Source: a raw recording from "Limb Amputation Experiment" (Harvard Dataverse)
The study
The authors image the ventral nerve cord of living adult flies repeatedly through an implanted dorsal thoracic window. In this experiment, ten adult females were imaged about daily for two weeks: five intact controls and five whose left front leg was amputated at about day 2.

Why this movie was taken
It is one control fly, with no leg removed, for comparison with the amputated group; it was not chosen for what it shows. Genotype: Act88F-Rpr/+; iav-Gal4/UAS-GFP. White is GFP in axons of chordotonal (proprioceptive) sensory neurons in the front-leg (T1) region: structure, not activity. Two-photon imaging under CO2. Inferred orientation: anterior up, fly's left on image left. Field 272 x 181 µm, 0.472 µm/pixel. Fifteen frames, one per day (frame N is day N after implantation), spanning 13.9 days, none missing. Each frame is a standard-deviation projection of 101 planes 1 µm apart, lightly smoothed, rotated and shifted for alignment, so depth is lost. Contrast and gain are constant, gamma 0.65, no bleach correction. Daily remounting, tilt, depth coverage, optical clarity and photobleaching can alter brightness and apparent shape, even on one side; black margins are outside that day's field.

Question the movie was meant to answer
With all legs intact, how do the shape and brightness of the labelled axons on each side compare from day to day over two weeks?

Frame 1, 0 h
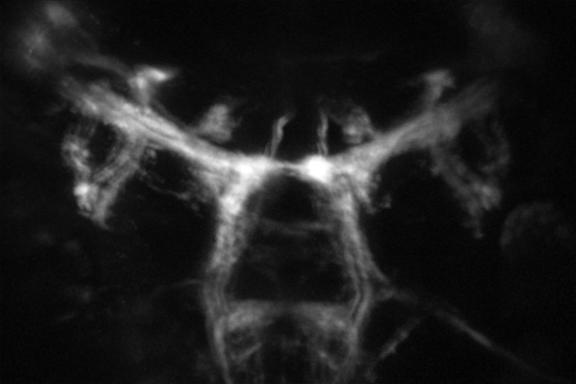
This fly's front-leg chordotonal neurons, stretch and vibration sensors, send axons into the ventral nerve cord. iav-Gal4 drives GFP in them. From other work, their cell bodies sit out in the leg, mainly in the femoral chordotonal organ, where they encode tibia position, movement and vibration, and their axons pass that information to local circuits and ascending pathways. The axons depend on those distant somata for supplies and survival factors, so amputation should trigger Wallerian degeneration; this uncut fly tests how stable the arbors are without it. Act88F-Rpr kills the indirect flight muscles, clearing the way for the thoracic window.

At day 0 both sides look intact and roughly mirror each other. A thick axon bundle runs in from each side to near the midline, where a thin bridge links the two; lateral branches form loops, and longitudinal tracts run posteriorly to a second, broader crossing band. Fine paired processes head anteriorly, probably ascending axons. The bundles are continuous, without the beading or gaps expected of degeneration. The left lateral bundle is brighter and the right has an intense medial spot, perhaps densely packed or overlapping axons; tilt or depth could also produce this asymmetry, so it serves as baseline rather than evidence of a biological difference.

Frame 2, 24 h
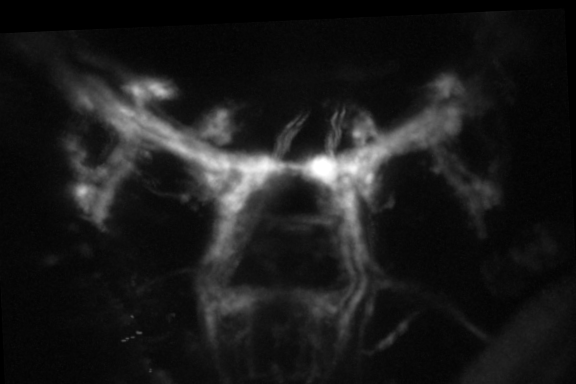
The chordotonal axons hold their wiring through 24 h, about when the comparison group lost a leg, as expected while their leg cell bodies still supply them. Both lateral bundles still run unbroken to the midline, the thin bridge and posterior crossing band remain, and I see no fragmentation.

GFP signal falls unevenly. The left bundle and tract lose 25-30%, the posterior band more than half, and the outer limb of the right lateral loop about half, while the right bundle barely changes and the right medial spot stays saturated, which could hide dimming there. GFP loss shared by all the axons would not readily give this patchwork. Retraction of the outer limb alone is possible, but uneven depth or clarity is likelier.

The paired anterior processes both lean toward the fly's right and separate into finer strands, while the posterior band lies about 5 µm closer to the midline bridge. Such coordinated change suggests that the cord was repositioned or tilted, rather than that axons grew. A broad diffuse structure, unidentified, now covers the right posterior edge and hides the end of the thin process there; it is probably neighbouring tissue.

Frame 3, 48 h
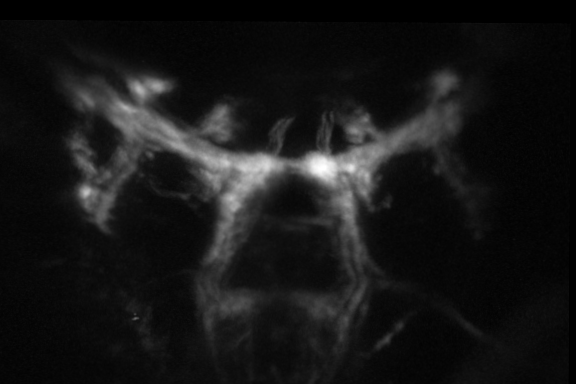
The chordotonal axons keep their wiring through 48 h, about a day after the other group lost a leg. Severed fly axons begin to degenerate within a day (PMC11724096), and nothing here suggests that these uncut ones are dying back: both lateral bundles, the midline bridge, the longitudinal tracts and the posterior crossing band remain continuous, without beading or gaps.

GFP signal is lower on both sides, by about a fifth in the left bundle and a third in the right, and the right medial spot's saturated core has shrunk. This broader dimming fits bleaching or poorer optical access better than axon loss, though lower GFP content is possible. The right lateral loop fades most: its outer limb can no longer be told from background and its inner limb has halved, while its left counterpart keeps most of its signal. Local retraction cannot be excluded, but the right bundle feeding the loop is intact, so uneven depth or clarity remains likelier.

The anterior processes stand more upright again, supporting the view that their lean came from cord posture or mounting. The right tract's bend hardly changes, however, so it may not share that cause.

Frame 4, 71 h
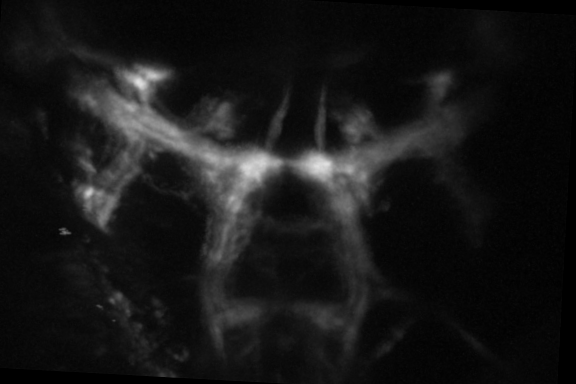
The chordotonal arbors keep their wiring through 71 h. Even a fine looping branch between the left lateral branch and the longitudinal tract is still there, although thin processes should be among the first to look broken if axons were dying.

The two medial patches now nearly match, because the right spot has dimmed by about a fifth while the left has barely changed. The right lateral bundle and its loop are also dimmer, by about 30%, and blurrier but continuous, while the left bundle has gained slightly. A loss shared by the right spot, bundle and loop fits poorer optical access on that side better than axon loss, though a real drop in GFP is possible.

Both anterior processes now appear roughly 10-13 µm longer and straighter. Matched growth in a day is possible but unlikely in mature axons; a flatter cord bringing more of their length into the stack is likelier. Two other changes agree: the posterior band lies about 5 µm farther from the midline bridge, and the right tract's bend has softened, favouring changeable cord posture over a fixed bend.

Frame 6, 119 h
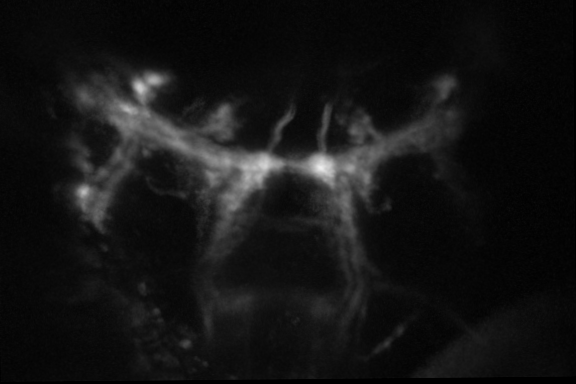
The chordotonal axons still keep their main wiring through 119 h, but the signal fades unevenly. The left longitudinal tract and posterior band lose about half of their signal since 71 h and the left bundle under a third, while the right bundle and tract lose less than a fifth. The right lateral loop is only a trace, yet the bundle feeding it stays continuous, the fine left loop branch survives and strands within the right tract are better resolved. Bleaching plus uneven depth or clarity fits this better than axon death.

A fine grain flanks the left tract and lies below the right medial spot only in this stack. It has no branches and was absent at 95 h, so brief movement or noise is likelier than fragmenting axons. The separate, larger granules posterolateral to the left tract were already bright at 71 h and are unidentified.

The anterior processes have shortened by about 6-7 µm and the left is wavier, as if slack; the posterior band has moved back toward the bridge and the right tract bends more sharply. That joint reversal supports changing cord posture over growth. The right medial spot dominates again.

The diffuse structure at the right posterior edge, almost absent at 71 h, has returned and now reaches farther in. It may be neighbouring tissue, and the thin process beside it has dimmed, possibly because it is obscured.

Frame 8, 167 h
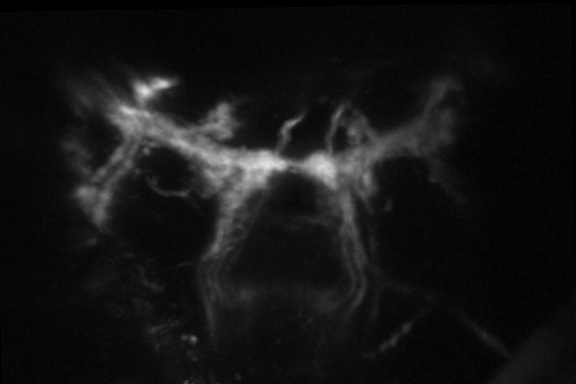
The chordotonal axons keep their wiring through 167 h, and both sides rebound after a dimmer, blurrier 143 h. The left bundle ends about a quarter brighter than at 119 h and the upper left tract gains a little, with its separate strands resolved; the right bundle, which had fallen by nearly half at 143 h, returns to its 119 h level. Dying axons would not recover in this way, so optical access and depth probably explain much of the earlier fading; new GFP from the leg somata could contribute. The posterior band does not recover, so the gain depends on place. The left medial patch now slightly outshines the right, so that asymmetry comes and goes.

The stub of the right loop's inner limb is crisper, though no brighter than at 119 h, which weakens the case for its retraction. As the diffuse structure at the posterior edge draws back, the thin process beside it reappears, supporting obscuration.

The fine grain beside the left tract and below the right medial spot is gone, having vanished from both places by 143 h. That joint disappearance fits a fault of one stack rather than loss of terminals. The larger granules posterolateral to the left tract remain.

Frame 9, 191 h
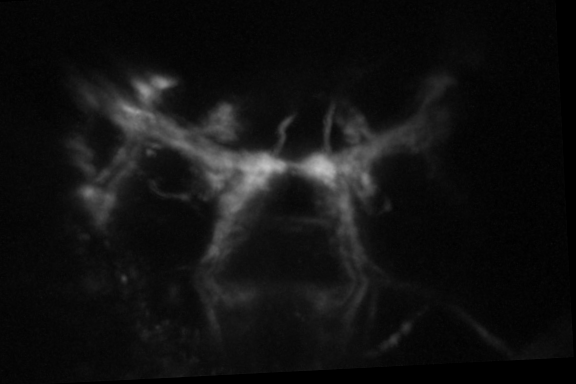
The chordotonal axons keep their wiring through 191 h, while most of the GFP gain seen at 167 h is lost. Both lateral bundles, the midline bridge, the tracts and the posterior band can still be followed, and the fine left loop branch keeps its shape, so nothing suggests dying back.

The left and right bundles each dim by about 40%, while the tracts and posterior band barely change, although the left tract's strands blur together. GFP is a stable protein and is unlikely to rise and fall this much within days, so changing optical access or depth over the front-lateral region is the likelier cause. This weakens my suggestion that new GFP from the leg somata contributed at 167 h. The right medial spot dims less than the left patch, and the two are now almost equal.

The stub of the right loop's inner limb fades by half, in step with the bundle that feeds it, which fits visibility better than retraction. The diffuse structure at the posterior edge is fainter and partly cut off by the field edge, while the thin process beside it persists, consistent with earlier obscuration.

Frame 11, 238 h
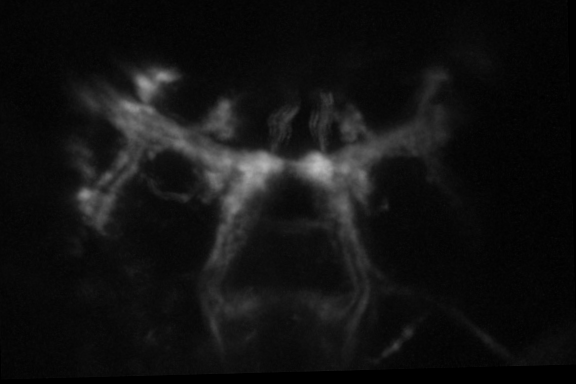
The chordotonal axons keep their wiring through 238 h. Both lateral bundles, the longitudinal tracts and the posterior band remain continuous, the fine left loop persists, and the paired strands of the left lateral branch separate more clearly. More of the right loop's inner limb is visible again, which strengthens the case that this limb was hidden rather than retracted; its outer limb remains unseen.

Each anterior process now appears as several parallel, wavy strands, where 191 h showed mainly one. Loosening of the axon bundle is possible, but at places each side shows four strands with the same spacing, about 2, 3 and 4 µm. That matched repetition suggests that the cord moved during the stack, recording the same axons at shifted positions, so new sprouting is unlikely. The processes also reach about 5 µm farther and the posterior band lies about 5 µm farther from the bridge, as a flatter cord would give.

Granules posterolateral to the left tract brightened into rounded clumps at 9.3 days and have almost vanished by 238 h. They are not continuous with the labelled axons, so mobile neighbouring tissue, cells or debris are likelier than axon terminals, though unidentified. The diffuse structure at the right posterior edge also strengthened and then receded, without lasting change to the nearby process.

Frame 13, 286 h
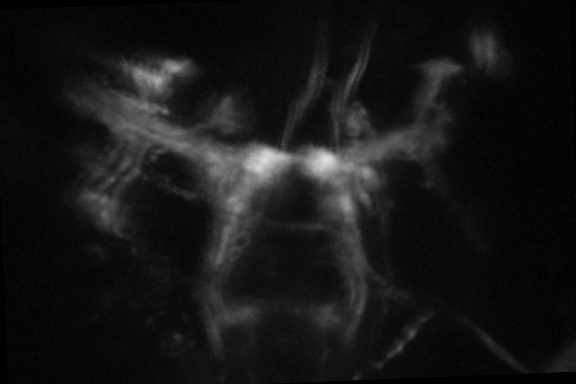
The chordotonal axons keep their wiring through 286 h, and what changes is probably how the cord lies. Both anterior processes now run roughly 25-30 µm farther than at 262 h and lean toward the fly's right. Mature axons are unlikely to grow that far in one day, by much the same amount on both sides. As at 71 h, the longer processes come with a greater distance between the midline bridge and the posterior band, now about 74 µm against 65 µm the day before, and with a left medial patch that nearly matches the right. The left tract also straightens. One change of pitch or stretch, bringing more anterior tissue into the stack, could explain all of these.

The right loop's inner limb and the thin bridge between the tracts are clearer, further evidence that this limb has not retracted; the loop's outer limb is still not seen, so its fate stays open. The right anterior patch, faint before, is now distinct.

Each anterior process had fewer strands at 262 h, supporting movement as the cause of the repeats at 238 h. The left lateral branch now shows similar wavy lines, so the paired strands I called better resolved may partly be repeats too.

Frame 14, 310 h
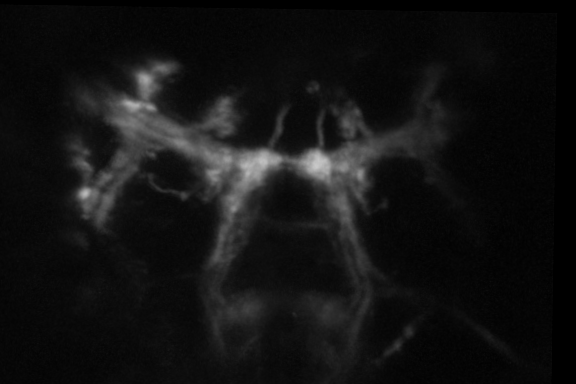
The chordotonal axons keep their wiring through 310 h, and the changes seen at 286 h largely reverse together. Both anterior processes, now single short strands, lose roughly 25-35 µm, the posterior band moves about 4 µm back toward the bridge, the right tract bends more sharply, and the right medial spot again slightly outshines the left patch. Dying axons could shorten, but matched loss on both sides with their roots intact is better explained by a change in the cord's pitch or stretch, which takes the anterior tissue out of the stack. A small rounded body about 5 µm across lies near the right process's tip but is separate from it, and is unidentified.

The fine left loop, doubled at 286 h, is now one clean line with a small swelling at its medial end. The left lateral branch has lost its wavy repeats but still divides into two limbs, so that pairing is probably real and only the extra lines came from movement. One swelling, possibly a terminal or a bend in depth, is not the widespread beading of degeneration.

The right bundle and its loop dim again and its far anterior patch disappears, while the bundle stays continuous, so lost visibility remains likelier than retraction.

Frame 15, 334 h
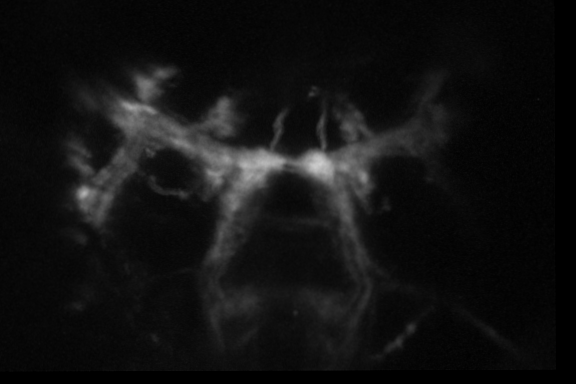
The chordotonal axons end the two weeks with their main wiring in place, and little changes in this last day. Both lateral bundles, the midline bridge, the tracts and the posterior band remain traceable, and the right medial spot still outshines the left patch. The short anterior processes and the bend in the tracts persist, so the cord probably lies much as it did at 310 h.

The left bundle and tract lose fine strand detail, and the left loop looks broader and softer while keeping its course. Its medial swelling stays put without further beading, which argues against progressive degeneration. Slight movement or poorer clarity probably explains the blur. The right loop's inner limb is nearly lost again, as it has been before reappearing; its outer limb has not been seen since 24 h.

Overall, gross shape is stable while brightness varies unevenly by day and side. In another intact fly of this dataset the right bundle almost vanishes by about 48 h and does not return, so even lasting loss of one bundle would not prove degeneration in the amputated flies unless nearby structures at the same depth stayed clear. This single fly cannot exclude subtle terminal remodelling or functional change.

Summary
Chordotonal neurons in each front leg sense joint position, movement and vibration (PMC8665017), and their axons carry that information into the ventral nerve cord. The axons depend on cell bodies out in the leg. Here those connections were never cut, and the main wiring can be followed from 0 to 334 h: two lateral bundles, a midline bridge, longitudinal tracts and a posterior crossing band. I saw no widespread beading or lasting break in these main paths.

GFP was brightest at 0 h and dimmed unevenly. The net loss in both bundles came within 143 h; they rebounded at 167 h and then varied without further net decline. The right lateral loop faded most: its outer limb was last seen at 24 h, while its inner limb came and went. The anterior processes looked long at 71 h and longest at 286 h, then short again by 310 h. They are probably ascending axons, since some leg club neurons send axons to the brain (PMC12048489). Reversible, paired change fits shifting cord posture better than growth and retraction. Bleaching and optical access probably explain much of the dimming.

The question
Partly answered. Gross shape is well preserved on both sides: the 0, 71, 167, 286 and 334 h frames show the same bundles, bridge and tracts. The left lateral branch and fine loop keep their course. The right loop's inner limb reappears at 238 and 286 h, against its retraction; the outer limb never does, so its stability is not established.

Brightness is less stable. With display gamma undone, bundle signal ends about 60% lower on the left and 75% lower on the right than at 0 h. Medial dominance alternates: nearly equal at 71, 143, 191 and 286 h, slightly left-biased at 167 h, right-biased at 0 and 334 h. The left-to-right bundle ratio rises from about 2.0 to 3.5. It also rises in two other intact flies but falls in two flies that lost the left leg, so a drop on the cut side runs against the usual drift. These projections cannot separate GFP content from bleaching, depth or clarity.

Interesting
The distance from midline bridge to posterior band varies between about 61 and 74 µm and, apart from 0 h, tends to be greater when the anterior processes are longer. The neck connective or cord may change pitch or tension. I am fairly confident that posture is involved, but its cause is unknown. Three-dimensional tracing while recording head position and gut fullness would test this.

A thin posterolateral process and its beaded side branch are prominent on the right, with only a faint possible counterpart on the left. The side branch is patchy throughout, including 0 h, so this is not late degeneration. Other flies of the dataset show a similar process and side branch on the left, which favours a one-sided view of a paired nerve. It could be the wing nerve, since iav-Gal4 also labels the wing's radius chordotonal organ (PMC12975126), but that is a guess. Whole-cord confocal imaging would help.

Granules posterolateral to the left tract are brightest between 71 and 214 h and nearly gone by 238 h. A rounded body lies beside the right loop at 0 and 24 h, and a diffuse structure comes and goes at the right posterior edge from 24 h. Haemocytes, debris or mobile tissue are guesses. Spectral imaging, GFP-negative flies and a haemocyte marker could distinguish these.

